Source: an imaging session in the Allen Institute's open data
# A motor cortex neuron that steers a water spout also reacts to its retreat

For sixteen minutes, one excitatory neuron in a mouse's motor cortex controlled a water spout. When the cell was active, the spout moved towards the mouth. A tone announced each trial, so one might expect the cell to learn to answer the tone.

Its response began before the tone. The neuron became active as the spout was pulled away from the mouth to reset the trial, and a large burst could bring the spout back within a second. The same cell became active just before the mouse licked. Its activity grew over the session, but it grew first in the seconds after drinking, when it could not move the spout. In this one mouse, the rewarded cell became more active without confining its activity to the useful moment.

## The circuit and the task

Layer 2/3 of motor cortex is a recurrent network that combines sensory and other long-range input and feeds the output neurons of layer 5. A brain-computer interface lets the experimenter choose which of its cells matters for reward. Daie and colleagues (2026, bioRxiv) found with this task that mice raise the activity of the chosen "conditioned neuron" within tens of trials. The change is sparse, is concentrated just before reward, and comes with changes in local connectivity.

Here, 20 hand-picked cells were followed about 125 µm deep in the primary motor cortex of a male mouse nearly five months old. Its excitatory neurons made the calcium indicator GCaMP6s, whose fluorescence is a slow, smoothed report of firing. Activity is given as a percentage of each cell's baseline fluorescence. The cells were watched for five minutes at rest and then through 80 complete trials.

Each trial opened with the spout withdrawing to a position about 7 mm away. The tone followed 0.18 s after the withdrawal began. The mouse then had 10 s to bring the spout back, which took about nine steps, and its next lick released water. The spout stepped whenever the conditioned neuron reached roughly twice its baseline brightness, and stepped faster for brighter signals. The loop delay was about 70 ms. The cell's trace alone reproduces the outcome of 79 of the 80 trials.

After a success the spout stayed at the mouth until the next trial. The protocol scheduled 1 to 4 s of blue light after every trial, starting about two seconds after reward or at the deadline. From one second after the light ended, the neuron had to stay below threshold for half a second. The next withdrawal came 0.6 s later, whatever the cell did meanwhile. The mouse succeeded on 67 trials (84%).

## The neuron responds as the spout retreats

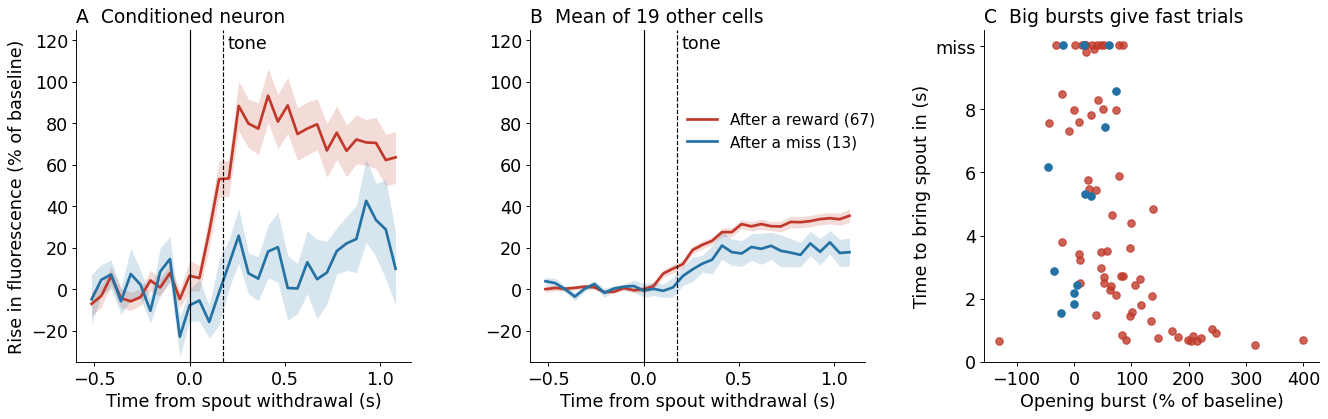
When a trial followed a reward, the conditioned neuron rose by an average of 81% of baseline within the first three-quarters of a second (panel A; shading in the figures is standard error). It was halfway up 0.15 s after the withdrawal began (95% interval 0.11 to 0.18 s), and clearly above its starting level before the tone sounded.

Misses provide a partial control. The tone was the same, but the spout had stalled out of reach, typically 2 mm along its track, so nothing was taken from the mouth. On the 13 trials that followed, the neuron rose by only 11%, indistinguishable from no response and well below its response after rewards (p = 0.0008).

The burst was not a rebound from the enforced quiet period. The cell started from the same level after rewards and after misses, and similar quiet spells elsewhere in the session were followed by a rise of only 16%.

The conditioned neuron was near the front of a broad wave. Sixteen of the 20 cells increased their activity at the start of trials that followed a reward. A few weaker responders were about as quick, three other strong responders were halfway up at 0.23 to 0.28 s, and several slower cells at 0.39 to 0.55 s. After misses, the other 19 cells kept about two-thirds of their average response, although it began only with the tone (panel B). Just one of them shared the conditioned neuron's clear dependence on the preceding reward. The local circuit therefore registered the start of a trial either way, while the cell that controlled the spout largely did not.

Large opening bursts gave fast trials (panel C; rank correlation with time taken, −0.50), as they must in a closed loop. The spout arrived within 1.2 s of the tone on 15 of the 67 trials that followed a reward, and on none of the 13 that followed a miss, a contrast that could still be chance (p = 0.11). The retreat cannot have started all of these. In six of the 15, the neuron was already above threshold just before the spout moved, against four of the other 52. Smaller bursts left the job to later activity, and overall speed did not differ reliably after rewards and misses (medians 3.4 and 5.3 s, p = 0.24).

The probable trigger of the average response is the sensation of the spout leaving, or a quick movement of the face or paws in reply. In the published apparatus, a pole on the spout signals its position to the whiskers. The difference could also reflect the state the mouse was in after drinking, since a full withdrawal always followed a reward. Either way, the response was present from the first trials of the day.

## The same neuron rises before unrewarded licking

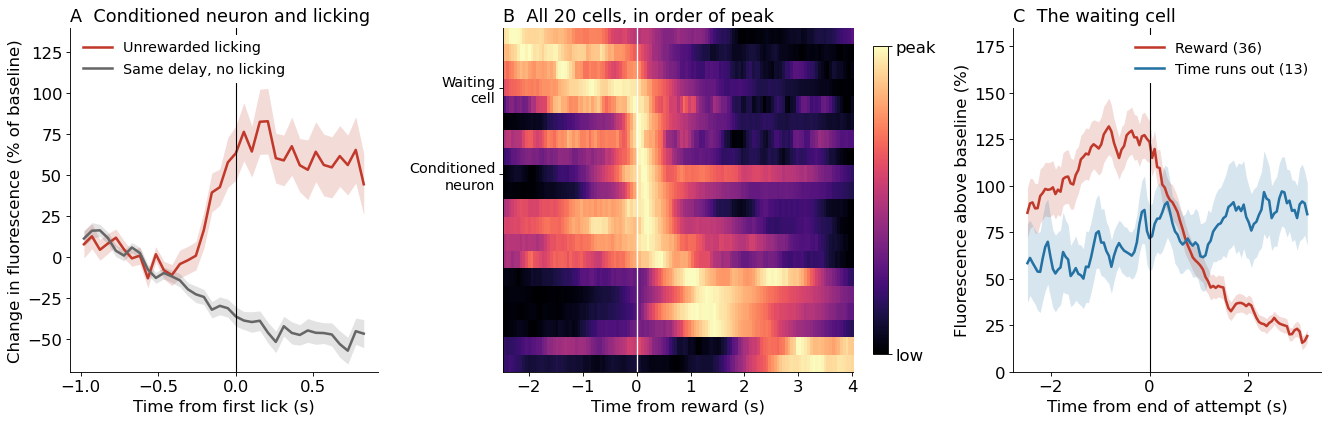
Activity just before reward says little about what the conditioned neuron normally does, because the task guarantees it. The pauses between trials are more revealing. On 50 occasions the mouse stopped drinking and later began licking again, with the spout stationary and no new water given.

The neuron began to rise about 0.2 s before the tongue made contact, when the jaw may already have been moving, and gained 66% of baseline (panel A). At the same delays after reward on trials without licking, it fell by 38%. The link was present but weak in the first 20 trials, with a gain of 19% against 88% later. It was also widespread: 18 of the 20 cells were more active around these bouts than in the matched periods, with the conditioned neuron among the strongest.

Many bouts were probably prompted. Twenty-eight of the 50 began 0.5 to 1.5 s after the blue light was due to end, against about 17 expected from their delay after reward. The mouse may have seen the light and used it to anticipate the next trial. When no licking followed the light, the neuron did not rise.

This suggests that the cell belongs to a network engaged when the mouse starts an action directed at the spout. An attempt to follow the departing spout would then explain the opening burst too. That part is a guess, because licks into the air and movements of the jaw and paws were not measured.

The cell did not need tongue contact. After three of the misses, with the spout out of reach, it produced bursts of 480 to 550%, close to its largest of the session. It also burst during rest.

## Cells peak in a consistent order around reward

Nineteen of the 20 cells were reliably modulated around reward, and they peaked at different times (panel B). The order is clearest in the 36 successes that took longer than 2.5 s, where reward was well separated from the start of the trial.

Five cells peaked while the mouse was still waiting. Nine, including the conditioned neuron, peaked within half a second after the rewarded lick, although most of these were already active during the wait. Four peaked at 1.1 to 1.4 s, about when the first run of licking ended (median 1.3 s). The last two peaked at about 3 s, after drinking had largely stopped, but only one of them did so reliably. The order held between alternate trials (rank correlation 0.89).

Fluorescence builds up while a cell fires, so a peak roughly marks the end of its strongest firing. Read that way, the nine cells were active during the spout's approach and the first licks, the four through the drinking bout, and the reliable late cell as it finished. The sequence probably follows the stages of the behaviour. Nothing here shows that each group drives the next.

Such different time courses also argue against a common artefact. Brain movement or stray light from surrounding tissue could add a small shared signal, but would hardly make one cell fall, another peak at once and a third peak three seconds later.

## A waiting cell switches off after reward but not after a miss

One early cell behaved as though it signalled an unfinished attempt (panel C). It climbed slowly after the trial began and stood 125% above baseline in the second before reward. Two to three seconds after reward it was down to 27%, and it fell on 35 of the 36 slower successes.

When time ran out instead, it stayed on, at 69% before the deadline and 87% afterwards. Just before the next trial it averaged 79% following a miss and 5% following a reward. Two other early cells were also significantly more active between trials after misses. The circuit thus entered each trial in a state that depended on the last outcome.

This need not be an error signal or a memory. The deadline had no tone of its own, and no cell responded reliably when it passed, although 13 misses could only reveal a large effect. The simpler account is that drinking ends a waiting state, and after a miss nothing ends it.

The other four early cells were the only four of the 20 that were brighter on average at rest than during the task. They may be cells of quiet wakefulness that are suppressed during drinking, perhaps through local inhibitory neurons, which were not recorded.

Misses did not begin as obvious lapses. The other cells' opening response was as large on trials that would fail as on those that would succeed. The conditioned neuron then stayed nearly silent, averaging 8% above baseline over the last eight seconds.

## Activity grew after reward before it grew where it was useful

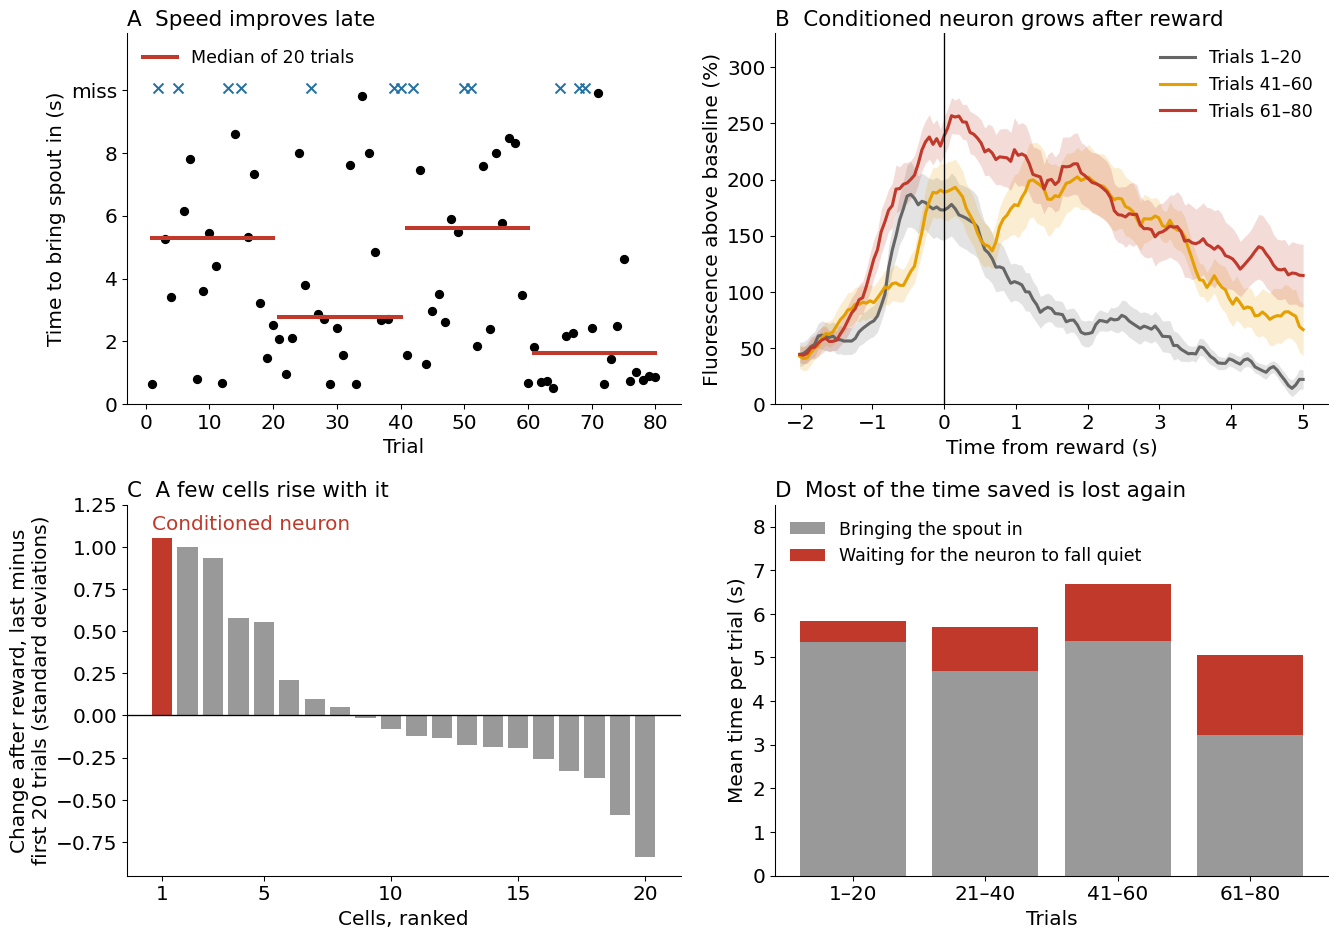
The mouse started out competent, and its success rate never changed: 16, 17, 17 and 17 rewards in successive blocks of 20 trials. Its speed was uneven (panel A). The median time to bring the spout in, counting misses as 10 s, was 5.3, 2.8, 5.6 and 1.6 s in the four blocks. Nine of the last 20 trials took under 1.2 s, against seven of the first 60. The improvement was late, and the trend across the whole session was not significant (p = 0.09). The experimenter eased the threshold slightly around trial 18, but the easier setting would have cut the first block's median only to 5.1 s.

The clearest change lay elsewhere (panel B). From one to four seconds after reward, the conditioned neuron averaged 68, 120, 166 and 176% above baseline in the four blocks (trend p ≈ 0.001). This was more than the fading tail of a larger burst. By trials 41 to 60 the cell had acquired a second peak, one to two seconds after reward and before the blue light was due, while its activity in the second before reward had not grown at all.

The opening burst followed a different course: 70, 67, 47 and then 139%. It doubled only in the last block, together with the runs of fast trials.

The whole field did not brighten. The median of the other cells after reward went from 43% to 39%, and the conditioned neuron's own baseline fell slightly. The brain shifted by only a few micrometres. That drift ran in parallel with time, and allowing for it weakened the trend without removing it.

The conditioned neuron's gain after reward was narrowly the largest of the 20, relative to each cell's variability (panel C). Four other cells rose by more than half a standard deviation, and two fell by as much. Two of the risers were the cells that, with the conditioned neuron, responded most strongly to unrewarded licking. Another was a slowly fluctuating cell that went quiet when the task began and later returned to its resting level.

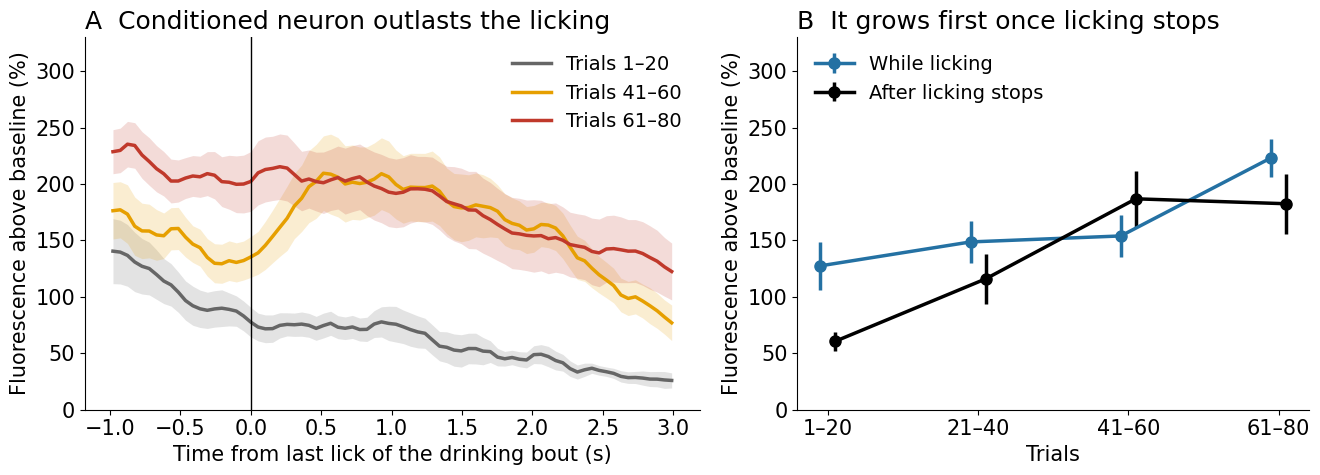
The added activity came mainly once licking had stopped (panels A and B). From the first block to the third, the neuron changed little during the drinking bout, from 128 to 154%, but tripled in the two seconds or so after it, from 61 to 187%. Only in the last block did it clearly rise during licking too. Over the session the mouse licked less, from about 14 to 11 times per reward, and its drinking bout shortened from 1.6 s to between 1.0 and 1.3 s.

One plausible mechanism is that reward strengthened the drive to a small group of cells tied to mouth movements, so that their firing came to outlast drinking. A new movement after drinking, such as grooming or a shift of posture, could give the same picture, and a single session cannot separate these or prove that reward caused the change. One common gain on all of the cell's responses fits less well, because the increases came at different times. Strong activity after one reward did not predict a large opening burst on the next trial (rank correlation 0.11), although that trial tended to be faster (−0.30 with time taken).

## Most of the neuron's output earned nothing

The spout could be moved during 38% of the session. Only 15% of the neuron's above-threshold signal fell within that time, and 75% came between a reward and the next trial. This imbalance is built into the task, because nine steps close the window however long the burst lasts. The same activity, shifted in time and replayed through the task's rules, gave a useful share of 13%. What changed was the total output, which tripled, so the useful share shrank from 29% in the first block to 12% in the last.

This had a price (panel D, above). From the first block to the last, the mouse saved an average of 2.1 s per trial in bringing the spout in. It lost 1.3 s of that again in waiting for the neuron to fall quiet, a delay that grew from 0.5 to 1.8 s, largely through three long waits (trend p = 0.08). Rewards rose only from 4.0 to about 4.5 per minute. Daie and colleagues report a similar lengthening of the pause between trials, by 1.15 s on average, so this cost seems to be a regular feature of the task.

Replay also shows how far timing mattered. Ten-second stretches of rest would have succeeded 43% of the time, or about a third of the time allowing for the brighter resting baseline. Stretches taken at random from the task would have succeeded 83% of the time, virtually the same as the real 84%. Those stretches include the activity that followed rewards, and can start in mid-burst. When replayed trials also had to wait for quiet, 80% succeeded, and the median time was 4.6 s against the real 3.4 s. The cell's general level of activity was thus enough for most rewards, and its timing saved about a second on a typical trial.

## What remains open

The blue light's target and delivery are undocumented, and the mouse had received an injection of an unidentified virus, so the light may have been meant to stimulate neurons. No cell showed a reliable abrupt change at its start or end. Because every trial had this period, a slower effect on the circuit, including on the growth after reward, cannot be excluded.

No pupil or body measurements were available, and the mouse's earlier training is unknown. The cells were selected by hand, so their proportions should not be taken for those of layer 2/3 as a whole.

What the session does show is that a conditioned neuron can have responses that the task does not ask for. This one rose as the spout retreated and as the mouse began to lick, and the apparatus sometimes turned the first of these responses into quick water. If the retreat is the trigger, withdrawing the spout several seconds before the tone should move the opening burst with it and make fast trials rarer.

